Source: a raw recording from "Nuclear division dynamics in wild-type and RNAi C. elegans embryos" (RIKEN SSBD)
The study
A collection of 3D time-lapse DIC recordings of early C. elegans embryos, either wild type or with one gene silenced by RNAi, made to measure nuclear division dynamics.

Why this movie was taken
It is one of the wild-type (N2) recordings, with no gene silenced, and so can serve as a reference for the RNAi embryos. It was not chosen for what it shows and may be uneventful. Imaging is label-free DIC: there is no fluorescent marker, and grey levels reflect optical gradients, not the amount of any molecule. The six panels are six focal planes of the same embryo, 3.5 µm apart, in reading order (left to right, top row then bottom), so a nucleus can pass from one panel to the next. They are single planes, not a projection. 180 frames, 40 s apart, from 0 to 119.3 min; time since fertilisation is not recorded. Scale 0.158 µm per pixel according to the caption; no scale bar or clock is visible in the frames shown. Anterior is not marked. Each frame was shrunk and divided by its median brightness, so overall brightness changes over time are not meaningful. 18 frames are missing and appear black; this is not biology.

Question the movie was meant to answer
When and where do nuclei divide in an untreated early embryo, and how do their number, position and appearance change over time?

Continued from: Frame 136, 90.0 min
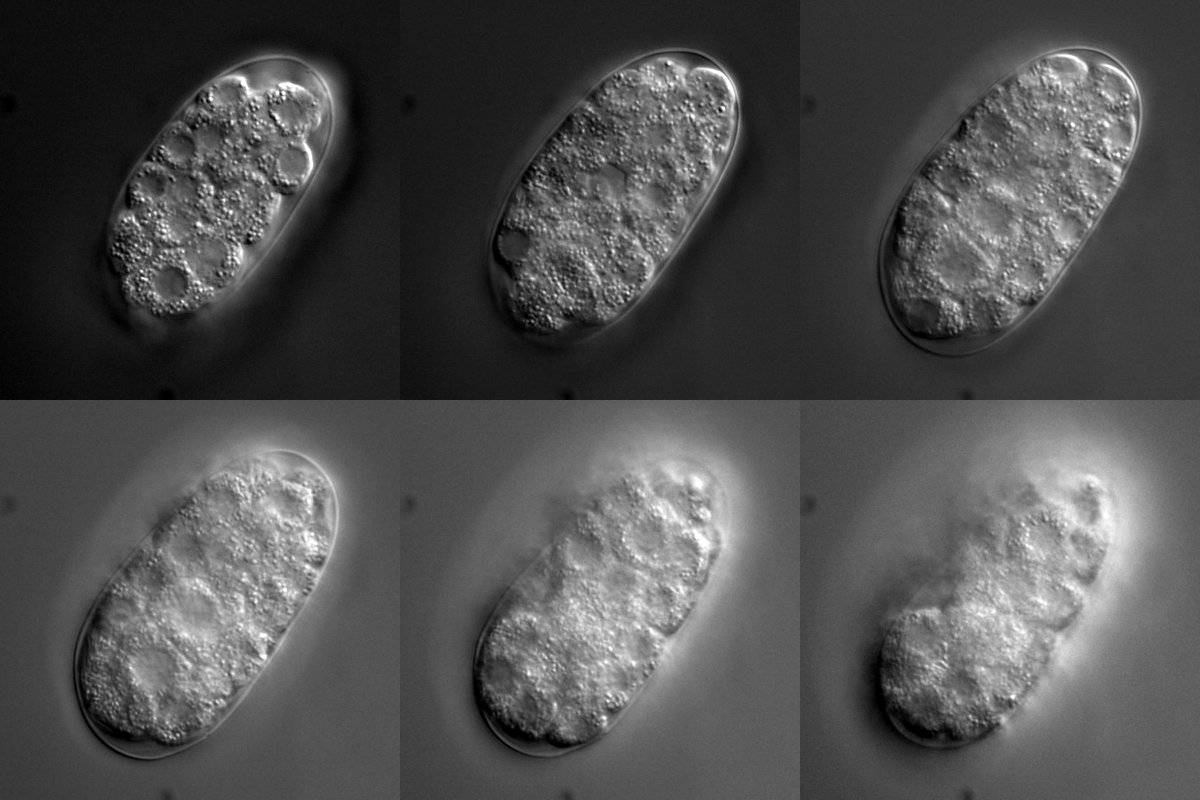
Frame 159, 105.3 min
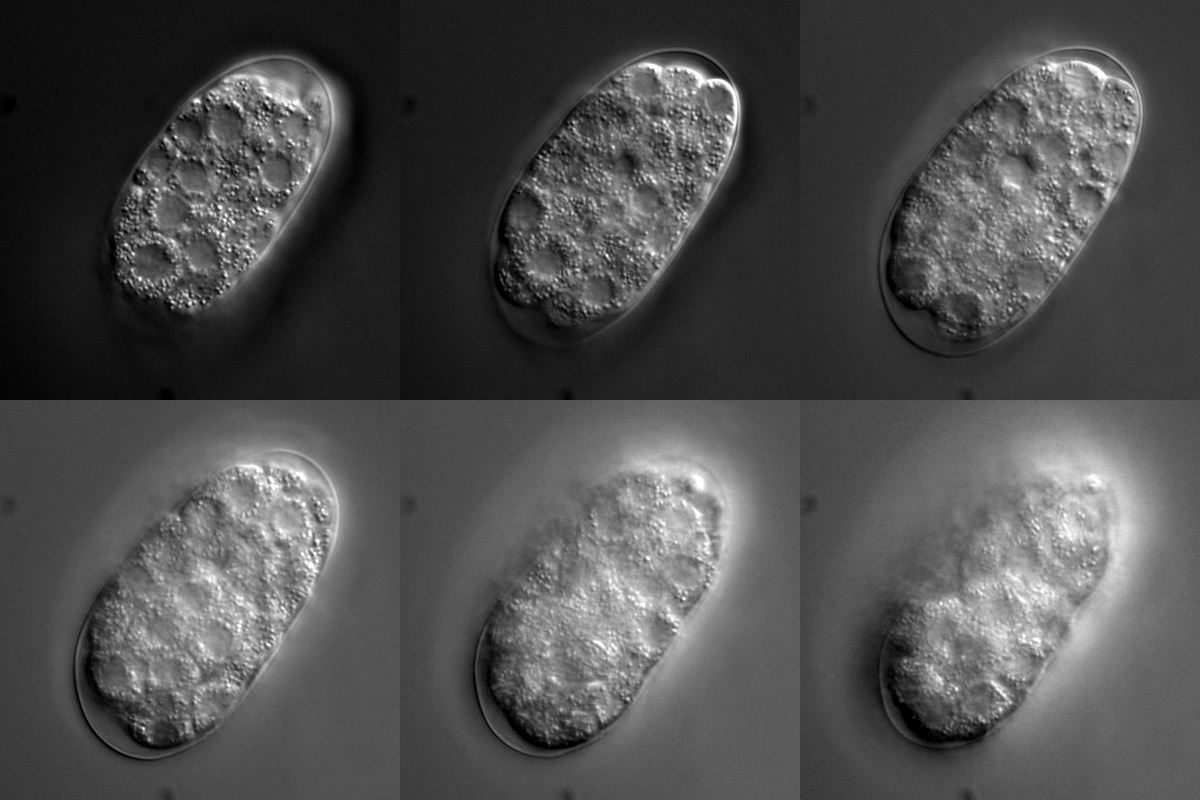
The AB lineage has returned to a broadly synchronous interphase after its 16-to-32-cell round. Smooth superficial cells with large, sharply bounded nuclei fill plane 1 by 105.3 min, and most outer clefts there have flattened, consistent with nuclear import and spreading adhesion. No general loss of nuclear outlines is visible. The AB rounds near 45, 62 and 88 min already show a lengthening cycle. In other DIC recordings of this embryo, the AB cycle lengthens as cell volume falls, through a longer intermitotic phase; whether the replication checkpoint contributes after the two-cell stage is unknown (PMC4309120).

The two large interior discs lost their outlines about a minute apart, the anterior one at 92–93 min and the posterior one at 93–94 min. Smooth areas remained nearby in plane 3 until about 97 min, and smaller clearings later appear there. These putative Ea and Ep cells may have divided, but no furrow establishes it. In plane 6, two posterior cells bulged apart at about 95–97 min, then their cleft closed by 100.0 min, either through division or gastrulation-related rearrangement. On the anterior side of the indentation, cells rounded up at 95–98 min and smaller lobes stood there by about 99 min, perhaps MS granddaughters dividing. The main indentation persists during AB interphase, making AB rounding alone less likely.

A slit in plane 3, glimpsed at about 94 min and steady from 98 min, may be a small blastocoel-like gap. Posterior cells, several with distinct nuclei, have drawn away from the eggshell, enlarging the fluid space.

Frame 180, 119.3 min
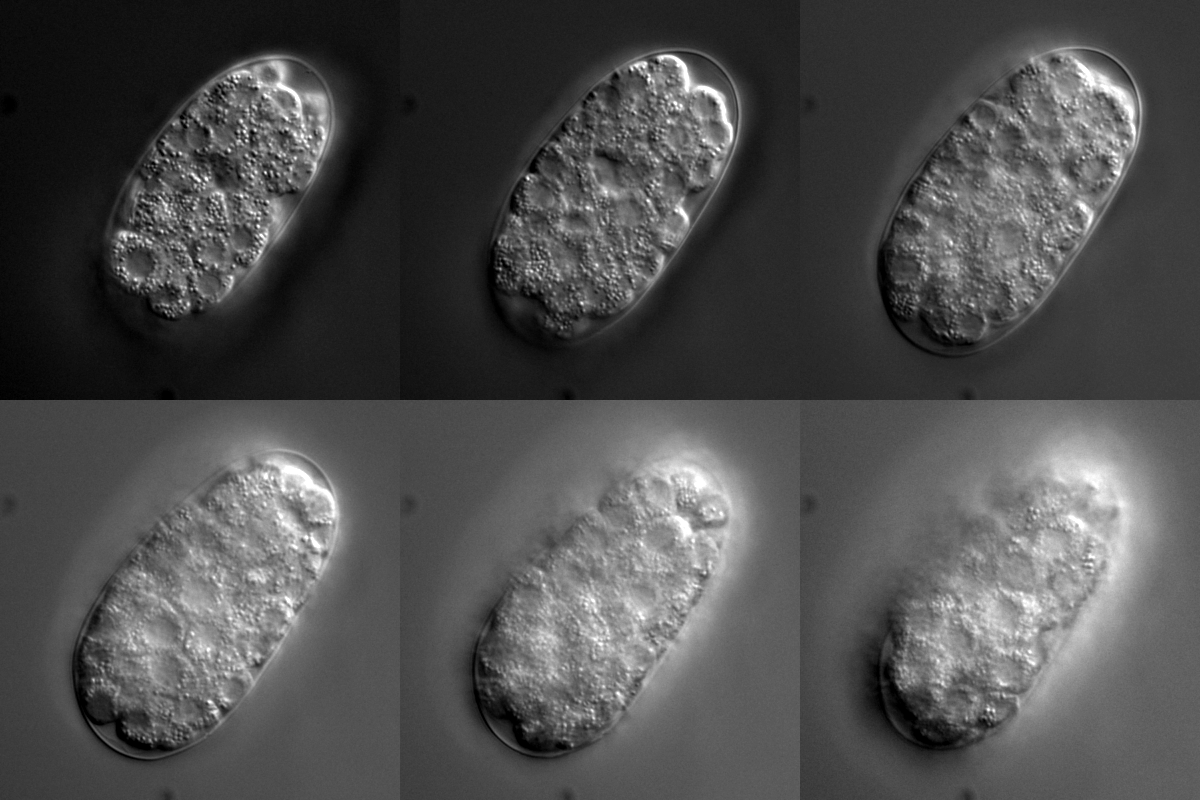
The AB lineage has probably gone through most of its 32-to-64-cell division, continuing broadly synchronous cycling at progressively smaller cell size. Most superficial nuclei were still sharp discs at 108.0 min; many blurred by 110.0 min and few remained in the anterior half of plane 1 by 112.0 min. By 117.3–119.3 min smaller cells there carry small re-forming nuclei, and rounded cells stand apart at the anterior end in planes 2–5. Individual furrows are not all resolved; completion would put the embryo at probably 80 or more cells.

A cell at the posterior end of plane 1 kept its nucleus throughout, only briefly less sharp around 113–115 min, perhaps a slower-cycling C descendant. The AB nuclei lost their outlines about 26 min after the previous round, against about 24–25 min for the interval before, so any further lengthening of the cycle is slight and close to the spread within a round.

The internal slit became clearer in plane 2 from 112.0 min, supporting a small blastocoel-like gap. Posterior cells have spread back toward the eggshell, while fluid opened around the anterior cells, probably through mitotic repacking. The indentation in planes 5–6 looks shallower, but internalisation cannot be confirmed.

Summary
A wild-type *C. elegans* zygote divides without growth inside a rigid shell, partitioning its cytoplasm into lineages with different cell-cycle clocks. In other work, PAR polarity sets these differences, while spindle forces and cell contacts orient the divisions. Here the zygote cleaved at about 3.3–6 min into a larger AB and a smaller P1. AB divided at about 17 min and P1 about 2 min later, giving a compact four-cell diamond by 25.3 min. ABa and ABp divided together near 30 min, mainly along the optical axis, and their daughters skewed. EMS furrowed at 34.7–35.3 min, and P2 divided unequally by 38.7 min. Further AB rounds came near 45, 60–62, 85–90 and 110–117 min, with MS and E dividing around 53 min and C around 57 min; P3's division was not resolved. Nuclei repeatedly formed, enlarged and lost their outlines as cells flattened together, then rounded up. By 119.3 min the embryo probably had 80 or more cells, with two putative E daughters possibly internalised.

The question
The movie answers this clearly up to eight cells, and only partly afterwards. The zygote's central nuclei (0 min) gave way to one nucleus per cell. ABa and ABp show large discs at 25.3 min while those of EMS and P2 are smaller, so nuclear growth follows birth order, although cell size may also contribute. At 35.3 min P2 keeps its nucleus as EMS cleaves. By 62.0 min AB cells divide in near-synchrony across the surface while several deep and posterior nuclei stay sharp. By 119.3 min nuclei are smaller and occupy every region. Overlap, missing frames and 3.5 µm spacing leave many later furrows unresolved, so late counts combine visible nuclei with expected lineage numbers.

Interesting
1. AB rounds grew further apart: about 14–18 min between successive losses of nuclear outline up to 61 min, then about 24 and 26 min. The largest increase precedes the 16-to-32-cell round, but the series is close to the gradual lengthening with falling AB cell volume measured in other embryos (PMC4309120), so a sudden step is not established. I am moderately sure, because rounds spread over several minutes. Tracking histone and PCNA reporters would time each phase; altering ploidy or depleting CHK-1 would test cytoplasm-to-DNA ratio and checkpoint control.

2. Nuclei on opposite sides changed depth in opposing directions between 40 and 45 min, and E and MS then reversed. The whole embryo may rock in its shell as AB cells divide. Confidence is moderate to low, since local repacking could contribute. Membrane-labelled light-sheet imaging could separate rotation from neighbour exchange, and removing the shell could test confinement.

3. Two large interior nuclei moved inward by 90 min, beside a persistent deep indentation; they lost their outlines at about 92–94 min. They may be ingressing Ea and Ep, but confidence is low without lineage tracing. An *end-1* or *end-3* reporter with NMY-2::GFP would test identity and apical contraction.

